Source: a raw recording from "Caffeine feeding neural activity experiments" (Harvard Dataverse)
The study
Five starved, tethered female Drosophila were imaged in 4-min trials before, during and after drinking sucrose alone (one fly) or sucrose with 8 mg/ml (one fly) or 40 mg/ml caffeine (three flies), to compare neural activity and behaviour. Controls are pre-feeding trials and the sucrose-only fly; trials of one fly are repeated measures.

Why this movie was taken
It is a post-feeding trial of high-caffeine fly 2 (40 mg/ml caffeine + 8 mg/ml sucrose, starved 21-23 h), starting 9.7 min after the feeding trial began. Top left: two-photon cross-section of the cervical connective, dorsal up (inferred), pan-neuronal GCaMP6f (green, calcium) and tdTomato (magenta, anatomy), not motion-corrected. Ascending and descending axons appear as ellipses; paired giant fibres lie at the dorsal midline. Top right: motion-corrected GCaMP dF/F, black 0 or less, blue 40%, red 100%, orange 200%, yellow 300%, white 400% or more; F0 is from this trial's dim frames, and residual motion can mimic signal, mainly at edges. Bottom: side view on an air-supported ball, head right, time-averaged, so steps are unresolved. 243 frames, 0.986 s each (16 scans averaged), 0-239.5 s; 0.48 µm/px across, about 0.5 vertically (inferred).

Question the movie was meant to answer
Does calcium activity in the connective change during this trial, where and when, and how does it relate to the fly's visible behaviour?

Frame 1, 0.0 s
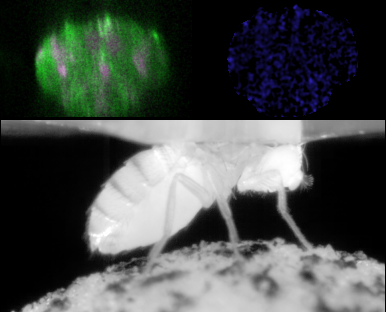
The cervical connective carries nearly all axonal traffic between the fly's brain and ventral nerve cord: descending axons deliver commands for walking, grooming and posture, while ascending axons report what the limbs and body are doing. Spikes open voltage-gated calcium channels, and GCaMP6f brightens as calcium enters; tdTomato marks the axons regardless of activity. The paired tdTomato-rich, GCaMP-poor ovals flanking the dorsal midline are probably the giant fibres, large escape axons.

The trial asks whether ingested caffeine alters this traffic. In other work caffeine blocks adenosine receptors, inhibits phosphodiesterases and, at high concentrations, opens ryanodine receptors that release calcium from the endoplasmic reticulum. A dose effect could therefore appear as altered firing or as calcium release without matching behaviour.

At present the connective is near its baseline. GCaMP fluoresces across the section, but dF/F is only scattered, weak speckle with no tract standing out, which looks like noise. The fly stands with its visible legs planted and sharp through roughly a second of averaging, so it is probably not walking. The abdomen is swollen, its pale ventral pleura stretched, consistent with a recent large meal, although this frame has no pre-feeding comparison.

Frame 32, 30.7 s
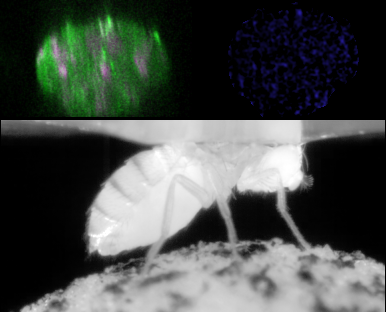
The connective stays near baseline while the fly keeps standing with its legs planted and mouthparts retracted, so neither the brain nor the nerve cord appears to send a strong, sustained burst through this section. The faint dF/F speckle thins and partly returns several times, sparsest around 22 to 25 s, without any tract separating from its neighbours. tdTomato brightness fluctuates in step with it, so most of this flicker is not calcium. Relative to tdTomato, interior GCaMP drifts down by only about 3%, which could be bleaching or a slight fall in tonic calcium.

The tissue creeps ventrally by about 1.5 µm until 29 s and is moving back dorsally by 30.7 s, so the crisper GCaMP-rich strands at the dorsal midline probably reflect that movement rather than firing. The abdomen stays distended. Quiet standing still requires motor output, but most of that can be maintained by local ventral nerve cord circuits and leg reflexes. Caffeine has produced no obvious calcium surge or locomotion here so far.

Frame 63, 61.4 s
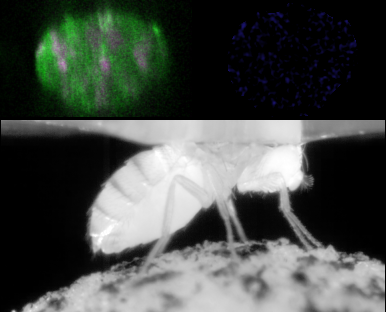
The fly is no longer simply holding still: it extends its mouthparts in a train of brief movements and repositions individual legs, without walking. A pale, round-tipped column appears beneath the head at 31.7, 35.6, 44.5, 47.5, 52.5 and 55.4 s, gone or much fainter between, so it is probably the proboscis extending six times in about 24 s. Proboscis motor neurons lie in the subesophageal zone of the brain (PMC5315463), so the movement itself need not send commands through the neck. Resting flies often make such spontaneous trains, and some ascending neurons in the neck encode how many have occurred over tens of seconds (PMC10076225).

A second middle leg starts to blur into view at 40.6 s and is planted by 45.5 s, as the abdomen tip draws slightly forward; a second foreleg appears by 61.4 s. The ball's surface shifts only slightly, indicating posture adjustments rather than locomotion.

The connective shows no matching sustained rise. A faint dorsal midline spot is clearest from about 33 to 42 s, but the section slides dorsally by about 2.5 µm as it appears, so it may be residual motion. Any axonal copy of the extensions is too sparse or small to stand out here.

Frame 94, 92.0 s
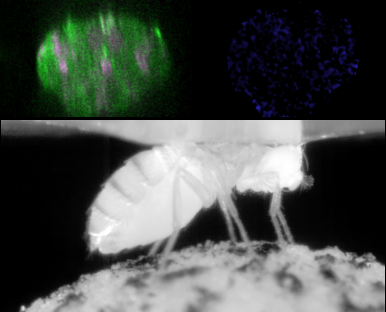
The fly breaks its standing bout with vigorous foreleg movement, and the connective's calcium rises modestly alongside it. The forelegs begin sweeping by 64.3 s and fan below and ahead of the head from 66.3 to 71.3 s over planted hind legs, probably foreleg rubbing or head grooming; a middle leg steps forward by 68.3 s. From about 72 to 76 s the legs reposition and the ball blurs. By 77.2 s all visible legs are planted in a new stance, and the ball's surface has turned toward the head, the direction that marks backward walking (PMC6197219), so this was probably a brief backward step.

GCaMP dF/F starts to rise at 66.3 s, is widest around 67 to 70 s and is back to weak speckle by 77.2 s. Relative to tdTomato, the dorsal midline strands gain about a quarter at 67.3 s and the interior only about 7%, so part of the apparent spread is not calcium. Descending commands and ascending leg feedback could both contribute. The lateral spots and the ventral-edge band near 74 s hug the borders while the section shifts, and may be residual motion. The return as the fly settles favours movement-linked activity over a lasting caffeine-driven release.

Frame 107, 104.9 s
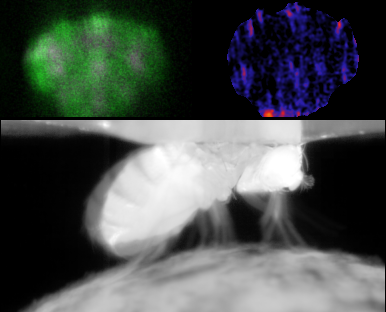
The fly switches from standing to vigorous movement of all its visible legs, probably its first true walking bout. It holds still until about 100 s, then shifts a middle leg at 100.9 s and lifts a foreleg by 101.9 to 102.9 s. Legs and ball are already blurring at 103.9 s; at 104.9 s the legs smear into several positions as the ball turns, though its direction is unresolved. The abdomen also bends forward and under, leaving a faint trace of its earlier position.

Calcium climbs over the same two seconds. Relative to tdTomato, the dorsal midline strands gain about 15 to 20% with the foreleg lift and first leg blur and about 35% by 104.9 s, while the interior reaches about 14%. Descending drive and ascending leg feedback would both be expected; in other work, about 60% of recorded descending axons encode walking (PMC9605690). The connective also blurs and shifts sideways by about 2 µm, so the narrow streaks and the strong ventral-edge patch may largely be residual motion, but interior GCaMP brightens without tdTomato, which favours real calcium entry. The quiet stretch beforehand argues against a sustained caffeine-driven calcium release.

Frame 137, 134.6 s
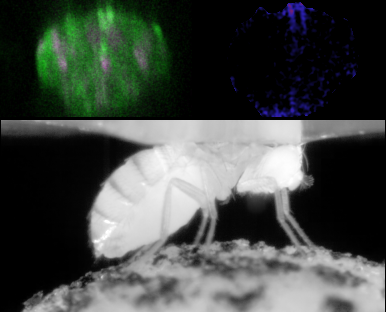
The fly sustains its bout for more than 25 s in alternating postures, then returns to standing, and the connective's calcium falls with it. It first moves with the abdomen mostly lifted, the forelegs fanning ahead of the head from 109.9 to 112.8 s. The abdomen then stays curled onto the ball from about 113.8 to 124.7 s with legs and ball blurred, so this is probably walking mixed with struggling. At 129.6 s the forelegs sweep ahead of the head as a hind leg holds still, more like head grooming. By 133.6 s every visible leg is planted, the abdomen has straightened and the proboscis probably extends.

Interior GCaMP rises most widely during the foreleg fan near 111 to 113 s, about 30% above standing relative to tdTomato, despite a sideways shift of the section. The dorsal midline strands brighten by 106.9 s, stay strong through 118 s, fade by 124.7 s and peak near 300% dF/F at 129.6 s. They rise whether the connective sits ventrally, as at 115 s, or dorsally, as at 129.6 s, and tdTomato does not match them, favouring genuine axonal activity. At 134.6 s the interior is back near baseline, but the strands remain about 30% above early standing, so their activity outlasts the bout.

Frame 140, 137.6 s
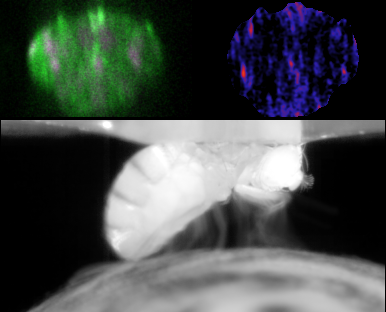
The fly abruptly leaves its standing pause for another vigorous leg bout, and calcium in the connective probably rises with it. It stands firmly through 135.6 s. At 136.6 s its legs and the ball soften slightly, so movement probably began partway through that averaged frame, and the pale shape beneath the head reappears, probably another proboscis extension. By 137.6 s the legs are a blur and the abdomen has curled forward and under. The ball's texture smears into arcs parallel to its outline, suggesting fast fore-aft rotation, as in walking, though the direction is unresolved.

GCaMP dF/F spreads as weak speckle at 135.6 to 136.6 s, too faint to call a preparatory command, then rises across the section at 137.6 s. Descending drive and leg feedback could both contribute. However, tdTomato shows the connective shifting sideways, so the strongest narrow streaks, near lateral tracts and edges, may be residual motion. The putative giant fibres remain GCaMP-poor, giving no sign of an escape command, although a single spike could be missed.

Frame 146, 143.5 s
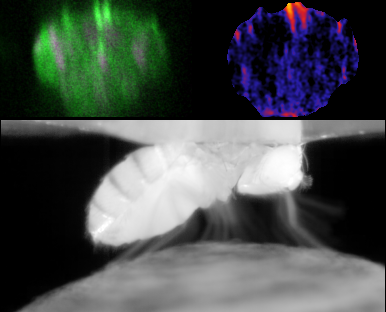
The fly keeps moving vigorously but in alternating phases, and activity in the dorsal midline strands follows some of them. Its abdomen is flexed down to the ball at 137.6 s, lifts and extends by 140.5 s, flexes again at 141.5 s, then is raised from 142.5 to 143.5 s. As it first lifts, the forelegs fan out ahead of the head; at 140.5 s a hind leg is nearly still while they cycle. Other legs and the ball stay blurred for most of the interval, so this is probably walking mixed with struggling or foreleg-led movements.

The paired strands' dF/F climbs to about 200-300% at 140.5 s, dips by 142.5 s and peaks again at 143.5 s. At 140.5 s the section sits about 2 µm dorsal and 2.5 µm to the side of its place in the preceding pause, and about half as far at 143.5 s, yet the second peak is as strong, and strand tdTomato barely changes at either. This supports real calcium entry. Both peaks come with a raised abdomen and forward forelegs, but the dip at 142.5 s falls while the abdomen is fully raised, so abdomen height alone does not explain them. Command and feedback cannot be separated. Lateral spots follow the sideways shifts, strongest at 141.5 s, and are less trustworthy.

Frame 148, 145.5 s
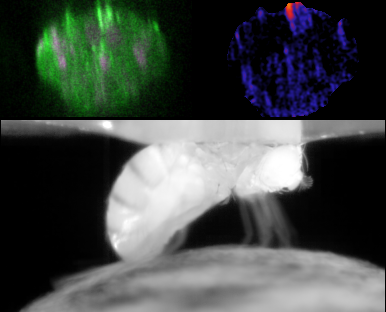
The fly flexes its abdomen again while still moving its legs, and calcium in the connective eases only slightly over the same two seconds. The abdomen begins to lower by 144.5 s and curls down to the ball by 145.5 s, as the anterior legs shift from ahead of the head to beneath it and a hind leg blurs under the abdomen. The ball sits slightly lower, so the fly may be pushing against it, which would fit struggling better than smooth walking.

dF/F fades across the interior and lateral tracts, but tdTomato shows the interior's GCaMP holding nearly level, so much of that fade is not calcium. One dorsal midline strand remains above 200% dF/F at 144.5 s while its partner is already near 100%; by 145.5 s they are near 150% and below 100%. The link to raised-abdomen phases is therefore loose: continued firing or slow calcium clearance could sustain the strands. The left-right difference may partly reflect imperfect motion correction, since both raw GCaMP strands remain visible. The ventral-edge patch weakens as the section shifts and sharpens, supporting a motion origin.

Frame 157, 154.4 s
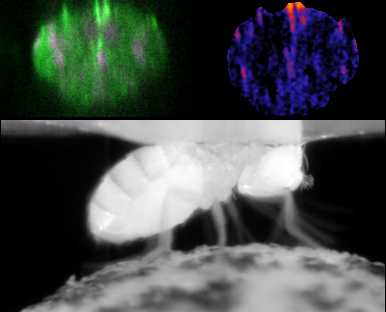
The fly shifts from whole-body leg movement toward foreleg sweeping over planted hind and middle legs, and the dorsal midline strands become strongly active again with that shift. The abdomen presses on the ball through 148.5 s, lifts partway at 150.4 s, flexes again, then extends clear by 154.4 s. By then a hind and a middle leg are nearly sharp, the ball has slowed, and the forelegs fan ahead of the head, probably grooming or reaching.

The strands' dF/F weakens by 150.4 to 151.4 s, then climbs to about 200-300% at 154.4 s. The weak signal during the partial lift refines my earlier link: foreleg sweeping with the rear legs braced fits better than abdomen height alone. Command and leg feedback remain inseparable. Similar sideways shifts at 150.4 and 152.4 s produce lateral spots but little midline signal, favouring real calcium entry, although the connective also sits more dorsally at 154.4 s.

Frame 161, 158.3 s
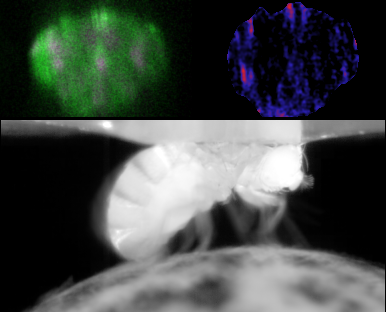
The fly finishes its foreleg sweep, settles for about a second, then launches another whole-body bout, while the dorsal midline strands' signal outlasts the sweep and declines unevenly. At 155.4 s the forelegs still fan ahead over sharply planted middle and hind legs, and the strands peak near 300% dF/F. By 157.4 s all visible legs are planted and a pale column beneath the head is probably the proboscis extending; the strands have fallen to about 130%, still well above early standing. By 158.3 s the abdomen curls onto the ball, the legs and ball blur, and the strands drop to about 90%.

This loosens my link to sweeping itself: the strands may also carry posture-related or mouthpart-related activity, or calcium may be clearing slowly. The connective sits about 4 µm dorsal of its early position at 155.4 s and settles toward it by 158.3 s, so displacement probably exaggerates the peak. The interior fades to near baseline during the pause and has only begun to recover at 158.3 s, which catches just the start of the new bout.

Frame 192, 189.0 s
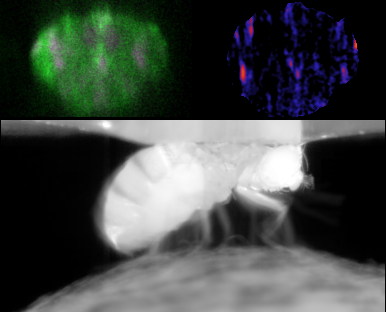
The fly keeps up near-continuous whole-body movement in changing postures, yet calcium in the connective does not build up. Its abdomen lifts briefly at 159.3 and 161.3 s and again from about 175 to 178 s, but is otherwise curled onto the ball while the legs cycle, probably walking mixed with struggling. The ball's texture smears into arcs at 163.3 s and turns nearly sharp in brief slowdowns at 167.3 and 184.1 s, when a hind leg stretches behind the abdomen. By 189.0 s the legs are cycling again and a foreleg reaches ahead of the head.

The interior stays about 10 to 15% above standing relative to tdTomato without accumulating. The dorsal midline strands reach roughly 100-130% dF/F at 163.3, 168.2, 179.1 and 184.1 s with the abdomen flexed, but stay near 50% at 174.2 and 189.0 s despite forward foreleg movements. My suggested links to a raised abdomen and foreleg sweeping therefore look weaker. Strand tdTomato also dims at both weak points, so tissue displacement exaggerates the dips. The recurring lateral spots follow sideways section shifts. Prolonged movement could reflect caffeine arousal, but this trial alone cannot separate that from hunger or tethering.

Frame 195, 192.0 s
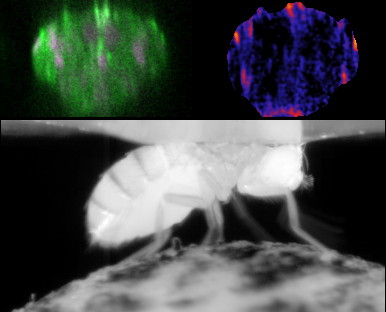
The fly brings its long bout to a stop in stages, and calcium in the connective does not simply fall with it. The abdomen moves first, starting to lift at 190.0 s and clear of the ball by 191.0 s while the legs keep moving and the ball is still turning fast. By 192.0 s the ball has nearly stopped, and the visible hind and middle legs and one foreleg are planted, though a faint blur ahead of the head suggests a brief foreleg movement during this frame.

The dorsal midline strands brighten and sharpen in raw GCaMP by 192.0 s, and dF/F reaches roughly 100-200% at their dorsal end. This again pairs strand signal with a raised abdomen and braced legs, which could reflect posture-related traffic. However, steadier tissue would also sharpen the strands, and the simultaneous ventral-edge band suggests displacement. The interior stays about 10% above standing relative to tdTomato, as would be expected while movement is only just ending.

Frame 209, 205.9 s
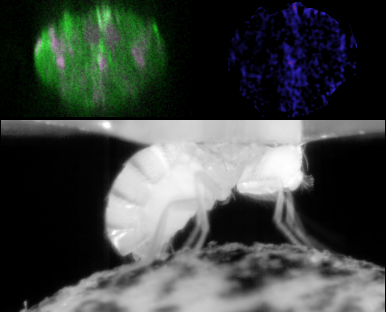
The fly rests for about ten seconds, then begins to move again with its mouthparts and abdomen before its legs. From 194.0 to 203.9 s its legs stay planted, and interior dF/F drops to sparse speckle, so the preceding bout leaves no lasting elevation there. A pale column beneath the head, recurring from 200.9 to 204.9 s, is probably the proboscis extending. At 203.9 s the abdomen tip smears downward over still-planted legs; by 204.9 s it is curled onto the ball, and by 205.9 s the legs have a new stance and a foreleg is moving.

Diffuse interior GCaMP brightens at 201.9 and 203.9 s, but tdTomato brightens equally, so this is not evidence of abdominal commands or feedback. The dorsal strands behave differently. Their tip stays near 100% dF/F through standing, and relative to tdTomato they sit about 27% above the standing level of the first minute. Ten seconds is too long for slow clearance, which I suggested earlier, so some of these axons probably keep firing. Their signal fades as the abdomen curls, while the section moves by only about half a micrometre, so posture-related firing fits better than displacement.

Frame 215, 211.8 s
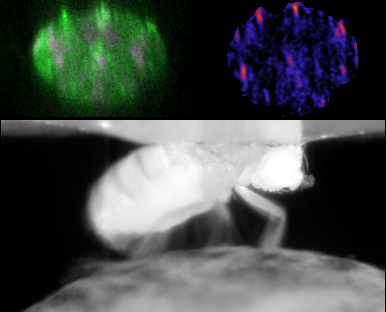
The fly turns its first leg shifts into another whole-body bout, while the connective's calcium signal climbs gradually rather than jumping at onset. By 206.8 s the legs and ball blur with the abdomen still curled onto the ball. A hind leg stretches out behind at 207.8 s, then the legs keep cycling, probably walking mixed with struggling. At 211.8 s the abdomen is lifting, its tip smeared, and the ball is moving fast.

Relative to tdTomato, interior GCaMP rises steadily from near baseline at 205.9 s to about 15% above it by 210.8 s; the apparent dip in dF/F at 207.8 to 208.8 s is shared by tdTomato and is not a pause in activity. The slow climb could reflect accumulating command and feedback traffic as the bout intensifies. The sharp lateral spots sit at places that lit up during earlier sideways shifts, so they are probably largely residual motion.

The dorsal strand tip strengthens by 209.8 s, before the abdomen lifts. Abdominal height therefore cannot alone explain it, although the section also moves about 1 µm dorsally then and the strands blur by 211.8 s.

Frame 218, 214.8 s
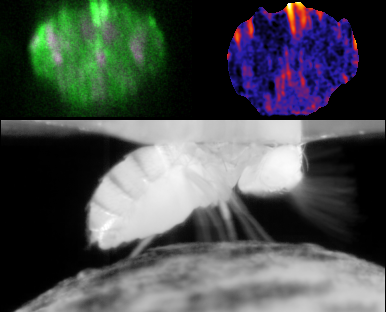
The fly lifts its abdomen and moves into vigorous foreleg sweeping, and the dorsal midline strands respond about a second after the lift. By 212.8 s the abdomen is raised and the ball has slowed, with one foreleg on the ball and a faint sweep ahead of the head, yet strand dF/F reaches only about 100%. The ball turns again at 213.8 s as the sweep widens. By 214.8 s the forelegs fan past the head over a nearly still hind leg, although other legs still reposition, probably in grooming or reaching.

The paired strands climb to roughly 200% and then 300-400% dF/F. Relative to tdTomato, nearly all of the gain has come by 213.8 s, when the section sits where it did in the last pause, so real calcium entry is likely. The final leap coincides with a shift of about 2 µm dorsally and 1.5 µm sideways and a tdTomato brightening, so displacement inflates it. This revives the link to foreleg sweeping that I weakened at 189.0 s, though not as an exclusive one. Ventral interior GCaMP also outpaces tdTomato by 214.8 s; in other work, two pairs of ventral descending axons encode head grooming (PMC9605690). The lateral-edge spots remain suspect. The putative giant fibres stay GCaMP-poor.

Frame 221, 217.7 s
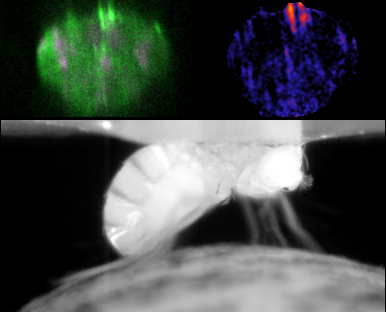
The fly ends its foreleg sweep by folding back into a crouched posture, and calcium falls across most of the connective while the dorsal midline strands stay active. At 215.7 s the forelegs still sweep ahead of the head as the ball speeds up. The abdomen then smears downward at 216.7 s and is curled onto the ball by 217.7 s, with hind legs blurred alongside it and other legs beneath the head. The ball has slowed by then, so the fly may be bracing or pushing rather than walking freely.

The strands hold about 200-300% dF/F through 216.7 s and near 200% at 217.7 s, with both raw GCaMP strands crisp. Their persistence after the sweep and after abdominal flexion suggests continued firing during the posture change, though calcium clearance may contribute. The ventral interior signal fades within about three seconds, fitting a transient rise, but the brief ventral-edge band at 215.7 s is probably displacement, which makes that signal less certain.

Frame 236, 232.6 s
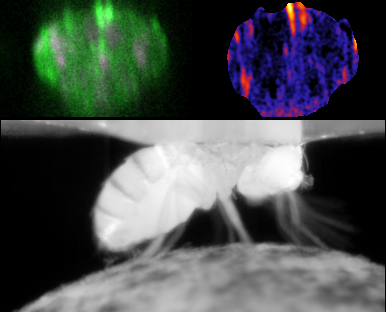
The fly alternates between braced foreleg movement and whole-body stepping, and the dorsal midline strands appear stronger around the braced phases. It stays crouched through 222.7 s, while the strands hold about 100-150% dF/F. At 225.6 s the abdomen begins to lift as the legs and ball blur, and the strands weaken slightly. At 226.6 to 227.6 s the hind and middle legs are planted, the ball slows, the forelegs sweep and the strands recover to about 175%. At 229.6 s the abdomen is still raised but stepping resumes and the strands drop to about 100%; by 232.6 s the forelegs fan over slower rear legs and one strand exceeds 300%.

This weakens the abdomen-height link and favours traffic related to bracing or foreleg grooming, but only moderately: one strand already exceeds 300% at 231.6 s, while the ball is still turning fast. The raw strands blur at both weak points, and relative to tdTomato they never fall below about 50% above early standing, so tissue motion creates much of the alternation. The ventral-edge band comes and goes without a consistent section position, and the lateral spots follow sideways shifts, so neither is good evidence for calcium.

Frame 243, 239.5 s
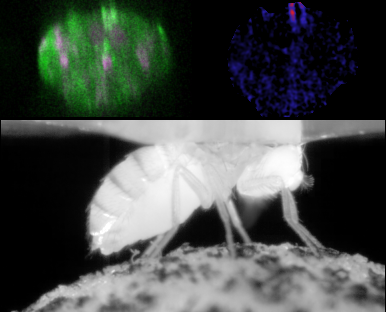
The fly ends the trial back in a standing pause, and connective calcium falls at two speeds. The foreleg sweep stops by 233.6 s with all visible legs planted and the ball sharp. A foreleg moves briefly at 235.5 s, bringing the forelegs nearly into line by 237.5 s, and a pale column beneath the head at 234.6 s and from 236.5 s is probably the proboscis extending.

Interior GCaMP returns close to baseline relative to tdTomato within about four seconds. The dorsal midline strands decline gradually, from about 240% dF/F at 233.6 s to 140% at 237.5 s and 85% at 239.5 s. In other work GCaMP6f's own signal decays at 1-5 per second at room temperature (PMC5138832), faster than this, and the section stays fairly steady, so continued firing probably sustained them. Their decline while the abdomen stays raised and the legs braced weakens the bracing link I favoured at 232.6 s.

Interior transients accompanied the bouts without lasting buildup, but the strands end about 30% above their early standing level relative to tdTomato. Because F0 comes from this trial, a steady caffeine-induced offset would be hidden; attributing anything to caffeine requires the control trials.

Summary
The cervical connective carries descending commands and ascending body feedback, and GCaMP6f reports calcium entry as its axons fire. The fly mostly stood for the first minute, with weak dF/F speckle (0.0 s) that mostly followed tdTomato brightness and so was not calcium. It made six probable proboscis extensions from 31.7 to 55.4 s. Foreleg movement from about 64 s accompanied a small, brief rise. Vigorous whole-body bouts ran from about 104 to 131 s, 137 to 156 s, 158 to 191 s and 205 to 233 s, separated by standing pauses. They probably mixed walking, struggling and foreleg grooming.

The paired dorsal midline strands responded most strongly, reaching about 200-300% dF/F near the foreleg sweeps at 129.6 and 154.4 s and 300-400% at 214.8 s. Relative to tdTomato they averaged about 50% above early standing during bouts and never matched one action exclusively. The interior averaged about 16% above, peaked near 112 s and returned close to baseline within a few seconds of standing. It did not accumulate, but the strands stayed raised in later pauses. The putative giant fibres stayed GCaMP-poor, giving no visible sign of escape commands.

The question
The movie answers this partly. Calcium changes in the connective with movement, most in the dorsal midline strands and more weakly in the interior. Both exceed what tdTomato in the same place shows, and section position explains little of the strand signal. Standing frames at 0.0, 134.6 and 239.5 s contrast with foreleg sweeping at 154.4 and 214.8 s. Lateral spots mostly follow sideways tissue shifts, and the ventral-edge band is also untrustworthy. The relationship to behaviour is loose: strands weaken during some vigorous bouts and persist into pauses. One-second averaging cannot order command and feedback or resolve steps. The sucrose-only fly's 10-min trial also shows signal rising with movement and falling near zero in pauses, so movement-linked calcium does not need caffeine. Because F0 is internal to the trial, a steady caffeine offset would be hidden.

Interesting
1. The strands stay raised in later pauses (134.6, 196.9, 239.5 s), about 25-40% above early standing relative to tdTomato, while the interior returns close to baseline. This could be a lasting arousal or posture state. Confidence is moderate that it is neural, because strand tdTomato is unchanged and the section moved about as far during early standing without such a rise; it is low on cause. The early proboscis train came without it, so extension count alone is unlikely. Pauses in the sucrose fly showed no comparable signal, but that is one fly whose F0 came from its pauses. Identified driver lines and silencing would test it.

2. A pale column beneath the head, probably the extending proboscis, recurs during standing (31.7 to 55.4, 133.6, 157.4, 200.9, 239.5 s). Similar extensions occur in the sucrose-only fly, and resting flies make spontaneous trains in other work (PMC10076225), so caffeine taste is not required. Confidence is fairly high that it is the proboscis, low on cause; bouts could hide it. High-speed head video, counted across pre-feeding and sucrose trials, would show whether caffeine changes the rate.

3. The distended abdomen repeatedly curls onto the ball during bouts (115.8, 145.5, 217.7 s). It might provide bracing, or gut distension might alter posture. Another high-caffeine fly holds a similar curl in most sampled frames, the sucrose fly less often, but one or two flies cannot establish a dose effect. Confidence is high in the flexion, low in its function. Testing could vary meal volume without caffeine, track the abdomen and image identified ascending abdominal neurons.

